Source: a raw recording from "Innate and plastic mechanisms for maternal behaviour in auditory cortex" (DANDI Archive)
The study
The authors image calcium in excitatory or inhibitory neurons of the auditory cortex of female mice while playing pure tones, recorded pup distress calls, or calls morphed to be faster or slower. They ask how much of the cortex's sensitivity to pup calls is innate, and how experience with pups and oxytocin shape it.

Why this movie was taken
It is one of the pure-tone recordings, here from a pup-experienced virgin female (mouse EV52, C57BL/6) co-housed with a mother and litter. In vivo two-photon imaging of left auditory cortex; a calcium indicator (not named in the metadata) in excitatory neurons brightens as calcium rises with firing. Tones in half-octave steps were played, but sound times are not stored, so brightening cannot be matched to a tone. One grey panel. The clip is raw frames 293-526 of 1450, at 3.90625 frames per s (about 0.26 s apart), and runs 0 to 59.14 s on its own clock. Each frame is a running mean of 3 frames (0.8 s), lightly smoothed, which blurs fast changes. Contrast is fixed, gamma 0.7. Motion and bleaching are not corrected; scale is not recorded; the picture may be rotated or mirrored.

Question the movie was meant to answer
Which excitatory neurons, if any, change in brightness while tones are played, when, and do they change together or separately?

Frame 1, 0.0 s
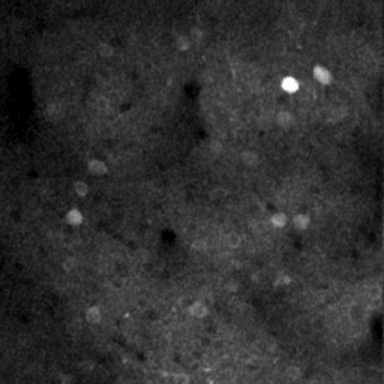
This patch of auditory cortex holds excitatory neurons, most likely pyramidal cells of the superficial layers, embedded in a felt of dendrites and axons and fed by blood vessels, which probably make the larger dark gaps because they carry no indicator. Tones reach these cells through the thalamus and cortical neighbours. When a neuron fires, voltage-gated channels admit calcium, the indicator brightens within a fraction of a second, and it dims over a second or so as pumps clear the ion. In mouse auditory cortex generally, neighbouring cells often prefer different frequencies and inhibition keeps responses sparse, so each tone should recruit only a few; here the test is which cells respond, and whether they do so together.

At this moment most neurons are dim, barely above the surrounding neuropil, which fits low calcium and little firing. A few show rings, with indicator in the cytoplasm around a darker nucleus. One soma is saturated and its elongated neighbour is moderately bright, while a close pair and a few scattered cells are weaker. The saturated cell may be firing, but a single frame cannot separate that from heavy expression or indicator filling the nucleus, as in an unhealthy cell; a later rise or fall would decide.

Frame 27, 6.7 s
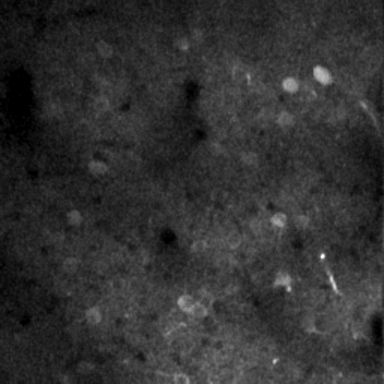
Firing here is sparse and brief, and one small group fires nearly together. Low in the field, a ring-shaped soma begins to brighten by 4.4 s, peaks near 5.1-5.6 s along with its processes above and below, and has lost most of that signal by 6.7 s. The triangular soma rises within about a quarter-second of it and peaks at the same time, with a thin process, probably its apical dendrite, running up toward the side-by-side pair. Short neurites around that pair light in the same second, so these elements may share an input, perhaps a tone. Calcium reaching the processes fits action potentials spreading back into dendrites.

Other stretches of neurite flash with no lit soma attached: one near the brightest cell peaks around 3.3-4.4 s, and another, to the right of the triangular cell, is still bright at 6.7 s. These are probably dendrites or axons of cells outside the focal plane, or local dendritic calcium events.

The formerly saturated soma dims steadily, as do a few others, while its elongated neighbour stays bright, arguing against a general focus shift. High expression alone therefore did not explain its brightness; its slow fall suggests waning firing or slow calcium clearance, perhaps with indicator in the nucleus.

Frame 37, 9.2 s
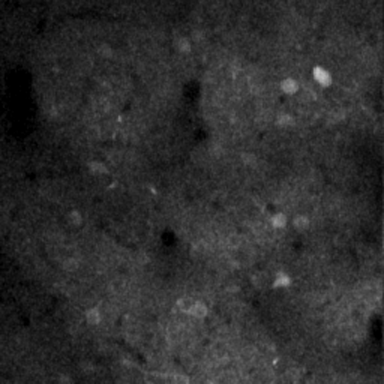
The same two neurons that fired near 5 s, the low ring-shaped soma and the triangular cell, fire together again and then fall quiet. The triangular soma has lost about half its earlier rise by 6.7 s, climbs again and peaks at 7.7 s, slightly higher than before, as short basal processes and its rising process light up. That shape suggests a pyramidal cell, with the rising process probably its apical dendrite. The ring-shaped soma peaks at the same time but at only about half its first height, while the soma touching it barely changes. A third, fainter soma farther to the right appears and is gone by about 7.9 s. A repeated pairing about two seconds apart makes shared drive more likely than coincidence, either from a tone or from spontaneous network activity.

The cells dim at different rates: the triangular soma is still bright at 7.9 s and fades through 9.2 s, when the ring-shaped soma has almost returned to its starting level. The triangular cell may have fired more spikes or may clear calcium more slowly. The bright neurites fade by about 8.4 s. The formerly saturated soma keeps dimming slowly, outlasting these bouts.

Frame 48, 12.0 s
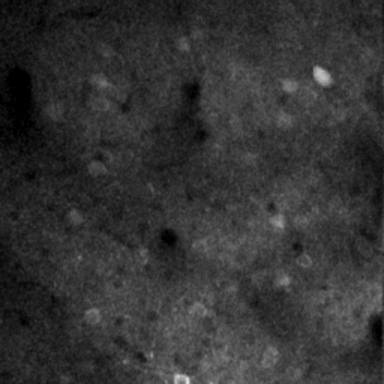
Firing passes to a new set of cells, and the surrounding neuropil then brightens with the last of them. A neuron high on the left, indistinct at 10.2 s, lights up by 10.8 s with several branches radiating from its soma. It fades through 11.5 s and is weak by 12.0 s. Lighting soma and branches together suggests spikes invading its dendrites, though synaptic input could add calcium there. A short neurite beside the side-by-side pair flashes earlier, near 10.2 s, with no clear parent cell.

A thin ring-shaped soma then appears above the triangular cell by 11.5 s, and a strongly bright ring emerges at the lower edge at 12.0 s with a fine process nearby. This last cell is probably firing hard. In the same half-second the neuropil across the lower half of the field rises by about 13%, while vessel lumens stay dark and the tissue hardly moves in the plane. The felt of dendrites and axons therefore probably carries a shared wave of input or firing, which could also bring up the faint rings seen at 12.0 s, although a small shift in depth cannot be excluded.

The triangular cell and the formerly saturated soma keep dimming. Single cells firing in turn fit sparse responses or spontaneous firing; the neuropil rise suggests that the event at 12 s is broader.

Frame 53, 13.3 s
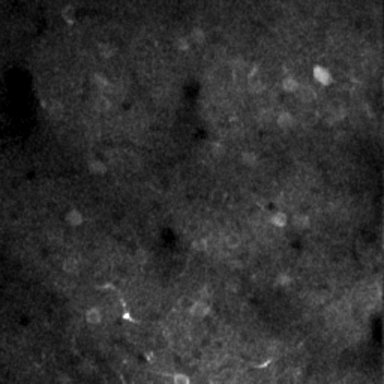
A brief, widespread rise in neuropil calcium passes, and activity moves from the lower-edge soma into neurites elsewhere. The neuropil in the lower half of the field peaks at 12.3 s, about 14% above its usual level, and is back to baseline by 13.3 s, while vessels stay dark. Many fine dendrites and axons are probably active together, with fewer somata clearly firing. The lower-edge soma is brightest at the same moment, then dims through 13.3 s without going dark, as expected if its firing has eased and calcium is being cleared. A curved neurite to its right lights by 12.3 s, peaks around 12.8 s, and then fades. Its link to that soma is unclear.

The strongest new event starts at 12.8 s as a spot to the right of the lower-left ring-shaped soma. By 13.3 s it is an intense, branched structure, narrower than the somata, with one arm reaching up to the level above that ring, so probably a dendritic branch point of an out-of-plane cell. The apparent spread is far slower than a back-propagating spike. Local dendritic calcium release could explain it, but so could dimmer branches becoming visible later, frame averaging, or movement into focus.

A faint soma at the upper edge also appears by 13.3 s.

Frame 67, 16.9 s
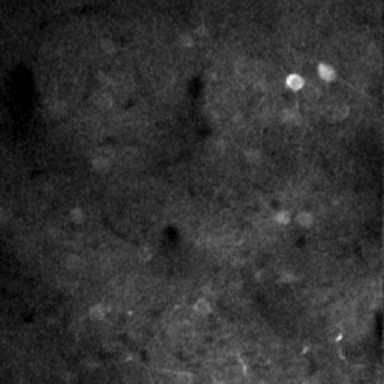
Two neurons fire about two seconds apart, each while its close neighbour stays steady. The dimmer of two side-by-side somata right of centre becomes a bright ring between 14.6 and 15.1 s, then fades through 16.9 s. This fast rise and slower decay fits a short burst followed by calcium clearance.

The formerly saturated soma then reignites between 16.4 and 16.9 s, with a fine process lit below it, while the elongated cell beside it hardly changes. The tissue shifts slightly, but movement alone would not single out this cell. Its dark nucleus and renewed response argue against the earlier suggestion of nuclear filling; its first brightness was probably the tail of a similar bout.

The branched structure loses its arms by 14.6 s, leaving a fading spot at the junction, where thicker cytoplasm may hold more signal. The curved neurite lights again at 15.1-15.6 s, so some elements are recruited repeatedly, either by recurring tones or spontaneously. Other neurites flash low in the field by 16.9 s.

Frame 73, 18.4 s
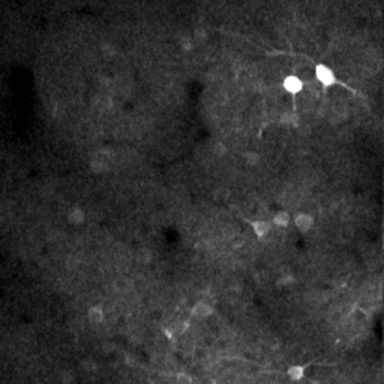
A second group of neurons is recruited about a second after the first strong responder. The reignited soma saturates by 17.2-17.4 s, and calcium signal appears in its descending process and faint side branches. Its elongated neighbour stays at its earlier level until about 17.7 s, then climbs through 17.9 s and saturates by 18.2-18.4 s as long dendrites light on both sides. This large rise shows that its earlier steady brightness was not its ceiling. Neighbours can therefore both be strongly active yet start at different times, perhaps because they prefer different tones or receive different local input.

The elongated cell has company: a tapered soma beside the side-by-side pair and another at the lower edge emerge around 17.7-17.9 s and strengthen with their processes by 18.2-18.4 s. Shared input, from a tone or spontaneous network activity, could recruit all three. Slight tissue movement may sharpen the pair's outlines, but would not explain these selective, branch-wide increases. The earlier low neurites fade as others light up.

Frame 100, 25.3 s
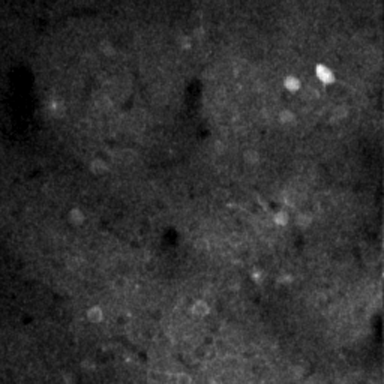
The strong group response is ending, and calcium falls from thin processes before somata. The two bright neurons lose most of their branches by 20.7-22.0 s. The first responder dims clearly by 23.0 s, while the elongated cell remains bright at 25.3 s. Thin dendrites generally clear calcium faster because they have more membrane per volume, though their weaker signal also drops out of view sooner. The tapered and lower-edge cells fade within a few seconds.

Recruitment continues elsewhere. By 19.5 s the triangular cell lights again with its rising process, as does a round soma on the left, and both then decay. The branched structure beside the lower-left ring also returns: a spot at 22.0 s has fine arms at 23.0 s, then shrinks. Its recurrence favours real, repeated activity over a chance focus shift. By 25.3 s, neurites light above the side-by-side pair and small spots appear beside the triangular cell and near the left vessel, probably from out-of-plane cells. Recurring tones or spontaneous activity could drive these repeats.

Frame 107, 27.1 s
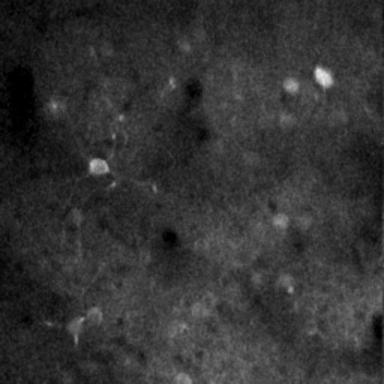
A neuron in the left half of the field, a faint ring until 26.1 s, fires strongly by 26.6 s and stays bright through 27.1 s. Fine branches radiate from its soma almost at once, consistent with spikes invading the dendrites. The bright beads along their paths are probably short stretches where tilted dendrites cross the focal plane, though local calcium hot spots or neighbouring cells' neurites could contribute.

A tapered body to the left of the lower-left ring lights over the same interval with a descending process and another to its left, while the ring changes little. Shared input could recruit both cells. This body is as broad as a soma and lies on the opposite side of the ring from the branched structure that flashed earlier, which stays dark now. It is therefore a separate element, probably a cell body grazed by the focal plane.

The spot near the left vessel leads, peaking around 25.9 s and fading as these cells light, so it probably belongs to another cell, perhaps a dendrite seen end-on. Neurites near the side-by-side pair also fade. By 27.1 s the neuropil has begun to rise across much of the field, by about 10%, so some of the change in faint rings may be shared activity, although slight tissue movement also blurs them. Neither would explain such cell-specific, branch-wide signals.

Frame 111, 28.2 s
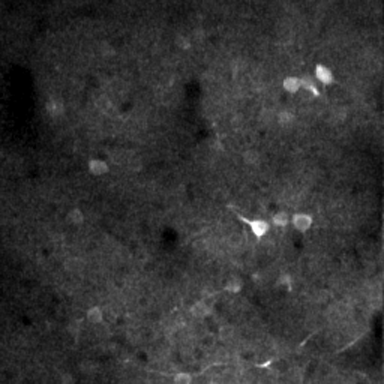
A new, partly overlapping group is recruited during a field-wide rise in neuropil calcium, as the left-hand neuron recovers. The neuropil in the lower half of the field peaks at 27.6 s, about 19% above its usual level, with a smaller rise above, and falls back through 28.2 s while vessels stay dark. The tapered soma beside the side-by-side pair is faint at 27.4 s, distinct with its long process at 27.6 s, and saturated by 27.9-28.2 s. The pair's right member becomes a bright ring by 27.9 s, while the left member between them barely changes. The neuropil thus suggests broad input, of which only selected cells make strong somatic responses. The tapered cell is the one active near 18 s with the elongated neuron, yet now that neuron does not rise, so partners vary. Different tones recruiting overlapping sets could explain this, as could spontaneous activity.

Between the elongated cell and its round neighbour, a small body or thick dendrite lights from 27.9 s, probably from a third cell. The lower-edge soma that fired near 12 s brightens modestly at 27.4-27.6 s, and low neurites light beside it from 27.6 s, including the curved one that also followed it then, so some may be its dendrites. The left-hand neuron loses its branches before its soma dims, again consistent with faster dendritic clearance.

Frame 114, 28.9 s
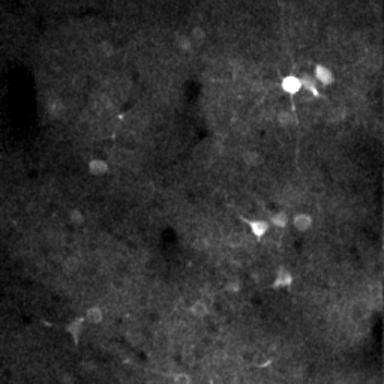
The round soma beside the elongated cell fires its second strong bout in this clip, and other neurons join within about half a second. This soma, the one that reignited near 17 s, becomes a bright ring at 28.4 s and saturates by 28.7 s. Its fine descending process can be followed farther by 28.9 s, and short branches appear above. Calcium there is probably crossing the detection threshold, since spikes travel much faster than this. The thread is thin and slightly beaded, so it could be an axon or a dendrite.

The triangular cell brightens over the same interval, the tapered body beside the lower-left ring relights by 28.7 s, and a spot and beads appear on the left, probably from an out-of-plane neurite. The elongated neuron stays steady. Shared tone input or spontaneous activity could recruit this set.

The earlier group is winding down: the right pair member dims, the tapered cell's process fades before its soma, and the low neurites recede.

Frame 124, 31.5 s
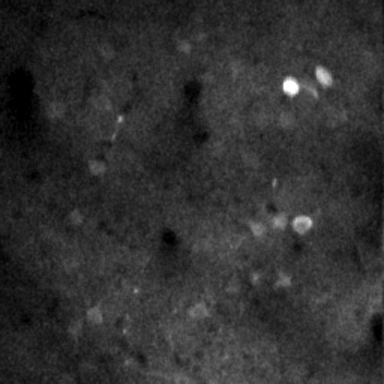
The group that fired near 28.5 s is recovering, and a single neuron then fires again out of a near-quiet field. The round soma loses its descending process and short branches by 30.2 s, yet stays saturated, its bright core only slightly smaller at 31.5 s. This is the same branch-before-soma clearance as in its earlier bout. The tapered and triangular cells fade steadily, and the body between the round and elongated neurons dims too.

The right member of the side-by-side pair, back to a dim disc by 30.2-31.0 s, is a bright ring at 31.5 s. This is its third clear bout, and its partner again barely changes, so this cell probably has its own preferred input, from a tone or local circuitry. The tissue shifts slightly at 31.5 s, but that would not brighten only one of two adjacent somata.

Brief isolated signals also appear: a spot beside the triangular cell peaks near 29.7 s, a short neurite above the pair lights from 30.7 s, and the beaded left neurite returns at 31.5 s, probably from out-of-plane cells.

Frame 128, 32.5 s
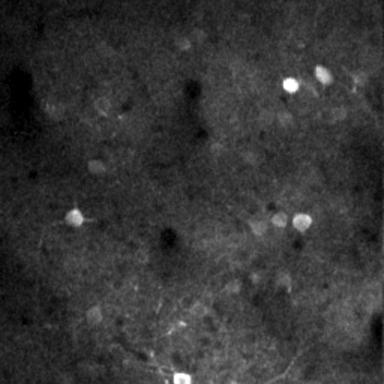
Two neurons far apart fire about half a second apart, and the neuropil rises across the field with the second. The rounded soma at the left edge of the field starts to brighten by 31.7 s, shows short processes on both sides by 32.0 s, and plateaus by 32.3-32.5 s. The lower-edge soma, only a faint outline at 32.0 s, is a strong ring by 32.3 s and nearly saturated by 32.5 s as branches light up and to its left. Over the same half-second the neuropil of the lower half of the field climbs by about 15%, with less change above, while vessel lumens stay dark. Many fine processes are therefore probably active together, and movement cannot explain the soma's rise with its branches.

The long curved neurite to its right lights in step, as one did near 12-13 s. That repeat makes a shared parent cell more plausible, though the neurite's apparently separate flash near 15 s leaves it open.

Neurites also light beyond the elongated neuron, which stays steady, so they probably belong to another cell. The beaded left neurite and the spot below fade. The right pair member stays bright, its ring filling in, perhaps through a small focus shift. Most of the somata already lit thus change little despite the wider rise.

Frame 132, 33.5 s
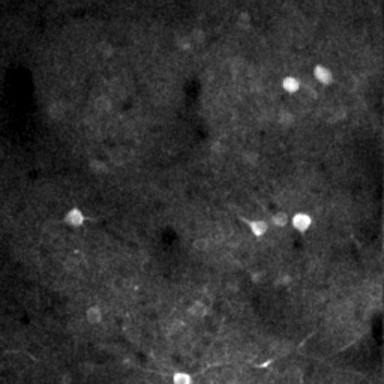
The tapered neuron and the right member of the side-by-side pair are active together again, as near 28 s, and the cell between them again takes no part. The tapered soma starts to brighten by 32.8 s as its process emerges, and it is strong by 33.0-33.3 s. The right pair member, already active, climbs to near saturation over the same interval. Both climb as the neuropil peaks at 32.8 s, about 21% above its usual level in the lower half of the field. Their first joint rise, near 28 s, came with a similar neuropil event, so a recurring network-wide input, perhaps a tone, is a simpler explanation than a private link between the two cells.

The lower-edge soma stays bright while its left branches fade. To its right, an intense node appears at 32.8 s and strengthens by 33.0 s, and a fine arc seems to join it to the soma by 33.3 s. A node in this place also lit after that soma brightened near 12 s and 28 s, which favours a common parent, though it has flashed without it. A small focus shift could change which segments are visible, so parentage stays uncertain.

The left-edge cell sags after 32.5 s and then climbs again by 33.5 s, beginning a second bout. The round soma slowly dims, and the elongated neuron holds steady.

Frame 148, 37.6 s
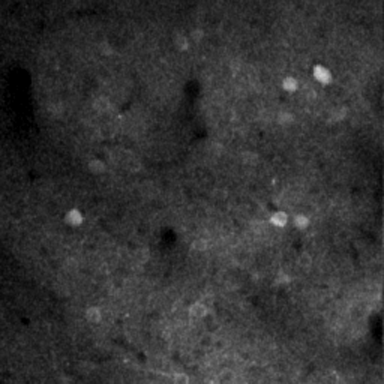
The left-edge cell fires a second, stronger bout, the rest of the last group recovers, and then a neuron that sat out its neighbours' recent bouts fires. The left-edge soma peaks at 34.0 s, well above its 32.5 s level, with processes lit around it, and loses half of that rise in about two seconds before a slower tail. The tapered cell loses its process by 34.8 s and its soma sinks into the neuropil by 37.6 s. The right member of the side-by-side pair falls more gradually, while the lower-edge soma drops fast, leaving a faint ring. These different rates probably reflect different spike counts and calcium clearance.

The pair's left member, steady through 36.9 s, is a bright ring with faint short processes by 37.6 s, while its partner keeps dimming. Its earlier silence therefore reflects selective input rather than an inability to respond. Neuropil across the field is rising again as it fires, so it may be one of few somata strongly driven by a broader input. A spot above it appears at 36.4 s, shows a fine thread descending toward it at 36.9 s, and fades as the soma lights. That could be its dendrite receiving input, or another cell's neurite.

The triangular cell brightens modestly around 35-36 s, and beaded neurites beside the lower-left ring flash near 35.6 s. The elongated neuron stays bright.

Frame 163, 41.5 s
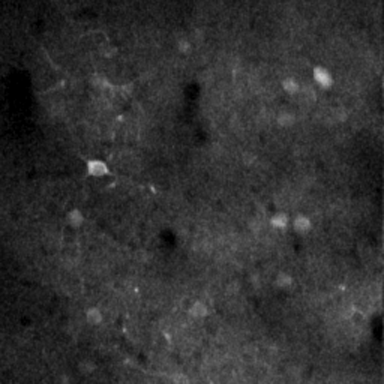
Firing moves across separate cells, starting during another neuropil rise, before one left-hand neuron responds strongly. The neuropil in the lower half of the field peaks at 37.9 s, about 12% above its usual level, and is back to baseline by 38.9 s. By 38.4 s a soma just above the lower-left ring lights with fine processes, a soma at the upper edge becomes visible, and a neurite lights low in the field. The tapered body to the left of that ring stays dark, so this is another cell. It lies where the branched structure's upper arm ended earlier, yet that structure's node brightens only slightly now, so a dendritic link between them is possible but unproven. The new soma and the neurite fade within about two seconds, while the upper-edge cell takes longer.

A branched neurite next to a low ring-shaped soma then appears by 40.2 s and strengthens by 41.0 s. The ring barely brightens, so the neurite may belong to another cell.

The left-hand soma, dim at 40.2 s, is rising by 41.0 s and intense by 41.5 s; it is the neuron that fired near 27 s. Two short neurites nearby are already bright at 41.0 s and do not climb with it. They may be its thin dendrites, where calcium rises faster, or another cell's. The branching neuron high on the left, active near 11 s, also brightens by 41.5 s, so the two may share input. The left-edge and round somata keep dimming.

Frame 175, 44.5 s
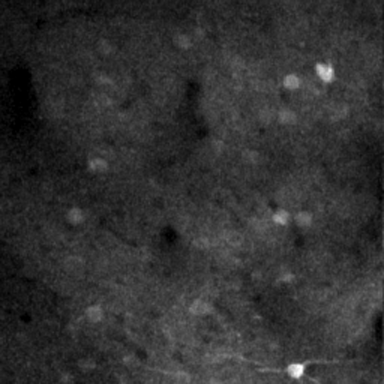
A lower-edge neuron fires strongly out of a mostly quiet field, after the left-hand cell has recovered. Its soma is barely visible at 43.5 s, bright by 44.0 s and saturated by 44.5 s, with processes lit on both sides and below, probably as spikes invade its dendrites. It sits where a lower-edge soma fired with the elongated and tapered cells near 18-19 s, and well to the right of the lower-edge soma that fired near 12 and 32.5 s. Now it fires without those two partners, so it too seems to have more than one effective input. The tissue shifts slightly, far too little to explain such a rise.

The left-hand neuron again loses its branches first, by 42.5 s, and its soma fades to a faint ring by 44.5 s.

Between these bouts, neurites flash without clear parent somata: a small branched one near the right-hand vessel at 42.0 s, one beside the central vessel at 43.0-43.5 s, and a vertical thread low in the field at 43.5-44.0 s. The tapered body beside the lower-left ring relights briefly at 43.5 s. The right pair member dims while its partner stays bright. The elongated neuron gains a notch, probably from a changed focal plane.

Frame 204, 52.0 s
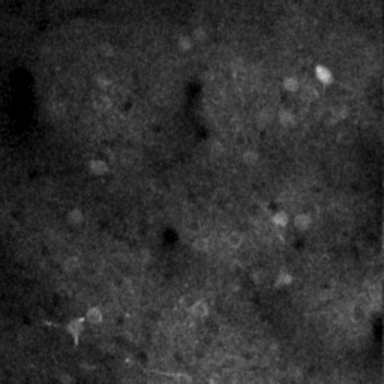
Sparse firing continues: the lower-edge neuron recovers, then a scattered group is recruited. That soma has lost its processes by 45.8 s and is nearly gone by 48.1 s. The left-edge cell and the round soma brighten modestly, peaking near 46.5 s before dimming. The round soma's slow climb over about three seconds is unlike its earlier abrupt bouts, so weak firing or the tissue shift at this time could explain it.

Between 47.1 and 48.1 s the triangular cell lights again with its rising process, alongside a soma high on the left with branches on both sides, the one active near 10.8 s. The branched structure to the right of the lower-left ring relights too, an intense node with a thin arm, as it did near 13 and 22.5 s, which supports a recurring out-of-plane dendrite. All three rise at 47.6 s within the time resolution, so shared tone input or spontaneous activity could link them. By 49.4 s the branches have faded and the right pair member is modestly brighter, while its partner hardly changes.

By 52.0 s the tapered body to the left of that ring has relit with processes to its left, below and toward the ring. Its broad, tapering outline favours a soma, distinct from the branched structure, which has faded. The ring barely brightens, and the elongated neuron has lost its notch, probably through a focus shift.

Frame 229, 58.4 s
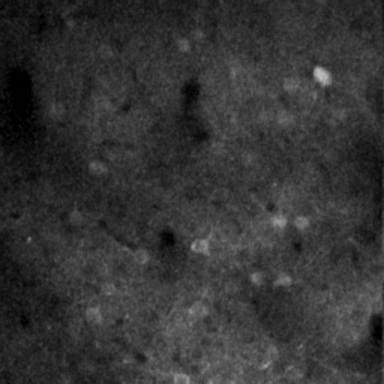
Two neurons near each other fire together, and then a different cell takes over. The right member of the side-by-side pair, dim at 53.0 s, is a saturated ring by 54.0 s, while its touching partner again barely changes. The small soma below the pair brightens in the same interval, with an intense core and faint threads, just after a modest neuropil rise at 53.2 s, so the two may share input from a tone or local circuitry. They then part: the right member decays steadily, while the small soma partly fades, brightens again near 55.6 s and only then declines. It flashed near 25.5 and 30 s without the right member, so the pairing is not fixed. The core suggests the focal plane grazes that soma or the base of a dendrite.

Just before this, at 53.0 s, neurites flash near the right edge, low in the field and at the foot of the adjacent triangular cell, which brightens little itself. At 58.4 s the neuropil rises again, by about 15% in the lower half of the field, as a ring-shaped soma beside the lower central vessel lights with a rising process, probably its apical dendrite. The round soma has sunk close to background while its elongated neighbour stays bright, so resting brightness, and perhaps ongoing firing, differs between neighbours.

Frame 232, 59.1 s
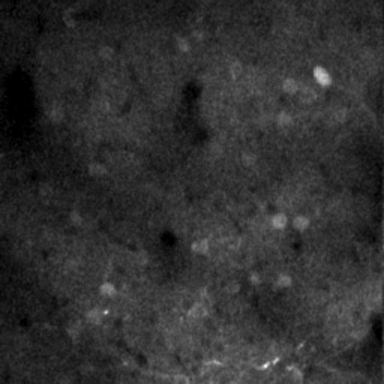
One neuron winds down as another fires, so the clip ends with activity still passing between separate cells. The ring-shaped soma beside the lower central vessel holds until 58.6 s, then dims by 59.1 s as its rising process disappears and the neuropil falls back to baseline. Focus drift probably hastens this, because the lower-left ring also fades and the side-by-side pair looks more filled in. Meanwhile a soma just above the lower-left ring brightens from 58.6 s and is bright at 58.9-59.1 s with a faint ascending process. It is the probable pyramidal cell that fired near 38.4 s, not the tapered body on the ring's other side. A spot immediately right of the ring intensifies sharply by 59.1 s while the ring stays dim. It lies closer to the ring than the branched structure's node, which stays dark, so it is a different neurite; one in this place also lit near 15.6 s.

Low in the field, short neurites strengthen steadily and another lights by 59.1 s without a clear parent. Across the clip, strong somatic firing was sparse and mostly separate, but brief neuropil rises recurred, the clearest near 12.3, 27.6, 32.8, 37.9 and 58.4 s. These intervals are all close to multiples of 5.1 s, a regularity that suggests the tones helped drive them, although no sound times are available to confirm it.

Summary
Excitatory neurons in this patch of auditory cortex fired mostly in sparse, brief bouts, while the surrounding neuropil rose and fell more broadly. In cortex generally, spikes open calcium channels and spread into dendrites, the indicator brightens, and pumps and buffers then clear the ion. Here somata brightened within about a second, often with their processes, and the processes usually faded first. The low ring-shaped soma and the triangular cell fired together twice, near 5.5 and 7.7 s. The round soma was bright at the start, dimmed, reignited at 16.9 s and fired again at 28.4-28.9 s. Its elongated neighbour joined only at about 18 s, with the tapered cell and the right-hand of two lower-edge cells, which fired again at 44.5 s. The other lower-edge cell fired at 12.3, more weakly at 27.5, and at 32.8 s. The tapered cell and the right member of the side-by-side pair rose together near 28 and 33 s, while the pair's left member, which lies between them, barely changed; that cell fired at 37.6 s. The left-hand neuron fired near 27 and 41.5 s, and the left-edge cell at 19.5, 32.5 and 34 s.

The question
The movie answers most of this. It shows which neurons change and when: the round soma (16.9, 28.9 s), elongated neuron (18 s), tapered cell (18, 28, 33 s), right pair member (15, 28, 31.5-33, 54 s), its left partner (37.6 s), triangular cell (5.5, 7.7, 19.5, 29, 48 s) and left-hand neuron (27, 41.5 s), among others. Strong somatic firing is mostly separate or in small, changing groups, which fits the sparse responses recorded in awake rat auditory cortex [PMC2214813]. The neuropil behaves differently: it rises over much of the field, most strongly in its lower half, by about 12-21% near 12.3, 27.6, 32.8, 37.9 and 58.4 s, while vessels stay dark. These rises recur about every 5.1 s (20 frames). Two other tone recordings, from other mice, peak at the same frame phase, clearly in one and weakly in the other; two pup-call recordings, one from this mouse, show no such rhythm. Rises of individual cells and neurites also cluster at this interval. Tones on a fixed schedule therefore probably drive part of the activity. Which tone drove which cell, and which bouts were spontaneous, cannot be told without sound times, and sound-evoked movement in depth is not excluded.

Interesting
1. The neuropil repeats on a 5.1 s schedule, but with very uneven size: some cycles, near 22.5 and 43 s, show almost nothing. If each cycle is a tone, this patch may be strongly driven by only some frequencies. Confidence that the rhythm follows the stimulus is moderate to high; the frequency explanation is a guess. Aligning all 1450 frames to the tone list, with depth motion measured, would test both.

2. The tapered cell and right pair member rose together near 28 and 33 s, skipping the neuron between them, and both times with a large neuropil rise. The right member fired without the tapered cell at 15 and 54 s, and the tapered cell without it at 18 s. Shared tone input explains this more simply than a special link. Confidence is low to moderate, with two joint events. Pairwise correlations after removing the tone-locked average would tell them apart.

3. The round and elongated neurons dimmed unusually slowly, with decay times of roughly 3-4 s and 7-8 s once off the display ceiling, against half-decays of about 1-2 s in most other cells. The elongated cell was also bright before and after its one large bout. Prolonged firing, heavy indicator expression, strong calcium buffering or poor cell health could explain this. The slow decay is clear; its cause is not. Cell-attached recording during imaging and a calcium-insensitive co-expressed label would separate these.

